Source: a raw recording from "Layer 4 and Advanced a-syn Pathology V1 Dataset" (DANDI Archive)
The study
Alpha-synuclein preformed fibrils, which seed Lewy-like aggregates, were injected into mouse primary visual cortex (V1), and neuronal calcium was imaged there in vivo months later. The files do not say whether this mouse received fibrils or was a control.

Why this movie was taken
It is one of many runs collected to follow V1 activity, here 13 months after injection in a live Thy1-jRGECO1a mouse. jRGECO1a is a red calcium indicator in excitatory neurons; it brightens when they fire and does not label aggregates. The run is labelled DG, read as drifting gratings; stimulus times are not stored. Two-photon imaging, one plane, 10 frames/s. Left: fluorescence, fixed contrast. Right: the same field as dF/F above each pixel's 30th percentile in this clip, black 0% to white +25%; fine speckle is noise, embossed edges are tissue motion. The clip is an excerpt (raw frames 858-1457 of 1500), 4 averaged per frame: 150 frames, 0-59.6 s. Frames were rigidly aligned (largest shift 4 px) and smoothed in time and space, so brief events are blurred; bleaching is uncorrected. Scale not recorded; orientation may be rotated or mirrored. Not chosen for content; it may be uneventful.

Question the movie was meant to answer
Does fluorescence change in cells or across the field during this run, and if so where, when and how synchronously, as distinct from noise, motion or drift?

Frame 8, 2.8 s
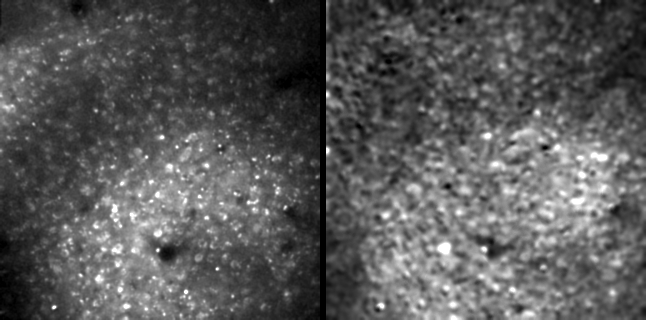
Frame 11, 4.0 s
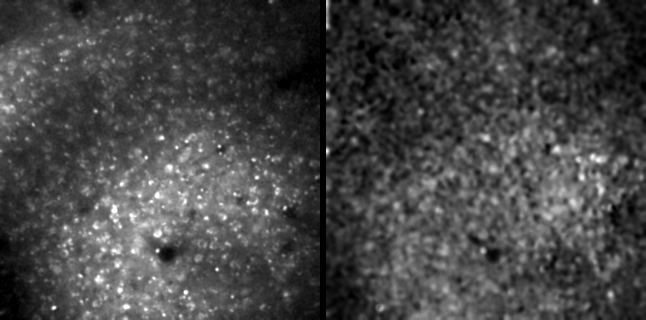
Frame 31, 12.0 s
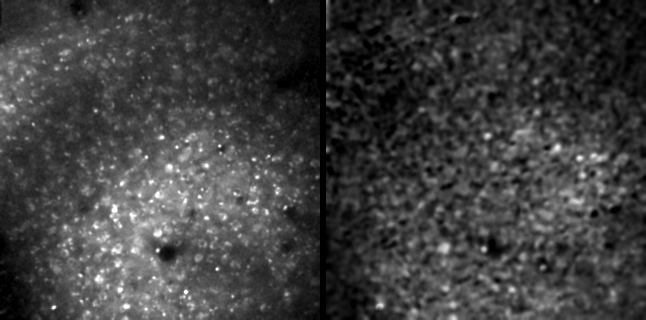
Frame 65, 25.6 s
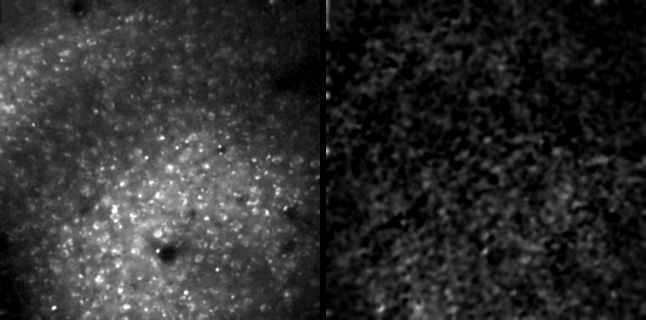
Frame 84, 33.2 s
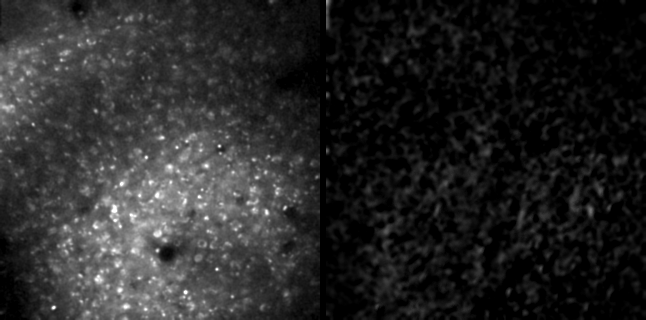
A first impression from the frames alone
Neuropil lifts recur roughly every 4 s, a possible hidden trial rhythm. The notes log field lifts near 2.8, 6.8, 10.8, 15.2, 22.8, 26.4, 30.4 and 34.8 s. All fall within about 0.4 s of a 4 s grid starting at 2.8 s, with 18.8 s missing. Three of the neuron's four bursts (2.8, 6.8, 15.2 s) also fall on it. Inference: this could be a repeating grating presentation driving many dendrites and axons weakly, with the tuned cell firing strongly on some trials only. Against it: lifts at 0.8, 12.4 and 32.4 s are off the grid, the later rises at 50.0 and 53.2 s fit worse, the pattern was found after the fact, and slow arousal rhythms or periodic focal movement could look similar. The notes tested only the neuron for rhythm, not the field.

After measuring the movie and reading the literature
Hidden 4-second stimulus clock, possibly stray light
The brightness of the whole image pulses on a 4-second clock in all 5 visual-stimulation movies opened and not in the 1 spontaneous movie, but in 4 of those 5, including this one, the locked pulse does not measurably scale with tissue brightness, so it may be light from the stimulus screen more than neurons responding.

The first reader saw faint whole-field lifts about every 4 s and guessed a hidden grating schedule driving the neuropil. The rhythm is real; its source is not settled, and a neural one is not shown here.

What cannot be tested comes first. There is no stimulus log, no screen-on/laser-off control, no fluorescence-free area and no spontaneous run of this mouse.

The lifts are in the pixels at the stated times. Their times alone do not convince: with off-grid lifts included, 19 peaks fit a 4 s grid no better than shuffled intervals (p = 0.17). The waveform does better: local spectral peaks at 0.250 and 0.500 Hz, 4.0 s as best folding period, and a fold beating random rotation of cycles (p = 0.003-0.014). Motion and focus do not cycle with it. The strongest evidence is across movies: 5 of 5 grating movies from three mice lock at 4 s, and the 1 spontaneous movie, from another mouse, does not. The stimulus cycle is the natural inference.

Is it neuropil? A calcium signal should grow with the amount of labelled tissue. In this movie, with the phase chosen on alternate cycles and tested on the rest, the brightness-independent part is positive in 13 of 15 cycles (t = 3.4), while the brightness-scaled part is not detectable (9 of 15, t = 0.9). In 4 of 5 grating movies the locked pulse is more additive than that movie's own unlocked fluctuations. The exception is the 12-month run of the same mouse, which has a strong tissue-scaled response peaking near 2.9 s of the cycle and many locked cells. Its dark-pixel residual nevertheless pulses at 0.85 s, close to the 0.75 s pulse here. Stimulus light reaching the red detector would look like this, a known hazard of two-photon imaging (PMC9041195). I put it at about 60%.

Several measurements go against that. The 12-month run shows no additive excess. The spontaneous movie gives a borderline one, and most of its ordinary fluctuation is additive, so haze or out-of-focus tissue can mimic light. A vessel-lumen test was inconclusive. One mouse pulses a second later than the others. The proportional term is also too uncertain to exclude a neural share. Gratings do drive mouse neuropil (PMC5519560), so a mixture is quite possible.

The largest lifts, at 2.8 and 6.8 s, are bigger in bright tissue and are probably real neuropil events; whether evoked is unknown. The bursting neuron gave two clear bursts by my measure, too few to test.

What remains is practical: a recovered 4 s cycle in these five movies, and a caution that their field average should not be read as a visual response before an additive part is excluded.

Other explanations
(a) Grating-evoked neuropil as the main source here, about 28%. For: established response type (PMC5519560); the 2.8 and 6.8 s lifts are larger in bright tissue; the proportional interval [-0.37, 1.42] counts does not exclude it; out-of-focus glow could make it look additive. Against: proportional part t = 0.9; 6.6% of 287 cell ROIs lock at p<0.05, near chance, while the same test gives 27% of 226 in the 12-month run; phase opposite to that run's response.
(b) Arousal rhythm or chance in this movie, about 7%. For: the peak list is not significant and the fold fades in the second half. Against: same 4.0 s period across DG movies.
(c) Periodic motion or focus, about 2%: not seen here; sharpness and focus do lock in the 12-month run.
(d) Processing or encoding, about 3%: 4 s is exactly 10 movie frames, but the identically processed spontaneous movie lacks it.

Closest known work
Nearest for the signal: PMC5519560 (opened), neuropil in mouse V1 responds reliably and coherently to brief gratings. Same: field-wide neuropil with gratings. Differs: OGB/GCaMP6s, known timing, mean-luminance gray between stimuli; no additive component separated in the passages read.
Nearest for the cause proposed: PMC9041195 (opened), stimulation light interfering with two-photon detection. Same: artefact type. Differs: zebrafish and fly LED stimulator.
PMC10089923 (opened): arena lighting timed to line ends to keep ambient light out of the image; different system.
PMC6181368 (opened): Thy1-jRGECO1a cells respond to drifting gratings; passages read do not discuss light contamination.
PMC8643497 (opened): cortical calcium imaging in a fibril model; passages found had no grating data.
PMC4299654 (opened): stimulus and analysis software; nothing found on light leak.
Left as new: only the recovered 4 s cycle in this dataset and the caution about an additive part; no new biology.

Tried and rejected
0.25 Hz power against AR noise: not significant here. Peak-time Rayleigh test: not significant. Fine-structure slope test of additive versus proportional: too noisy. Second bump 2 s after the pulse: t = 1.3 here, 2.2 pooled over four DG movies, but 1.6 in the spontaneous movie, so not claimed. Vessel lumen test: inconclusive. The automatic detector found 0 active cells here and missed the visible bursting neuron, so its null for bursts does not count; a hand-placed region worked only at the third position. First additive fits used a phase picked from the same data; replaced by held-out fits.

Could processing produce it? Rigid alignment, 4-frame averaging and 1-2-1 smoothing blur the pulse (seen width about 1 s is near the limit) and cannot add a clock that the spontaneous movie lacks. Display clipping was tested: removing all clipped or saturated pixels leaves the result. I measured on the left panel converted back to counts, not on the clipped right panel. The excerpt is 15 cycles; the full 1500 raw frames were not available.

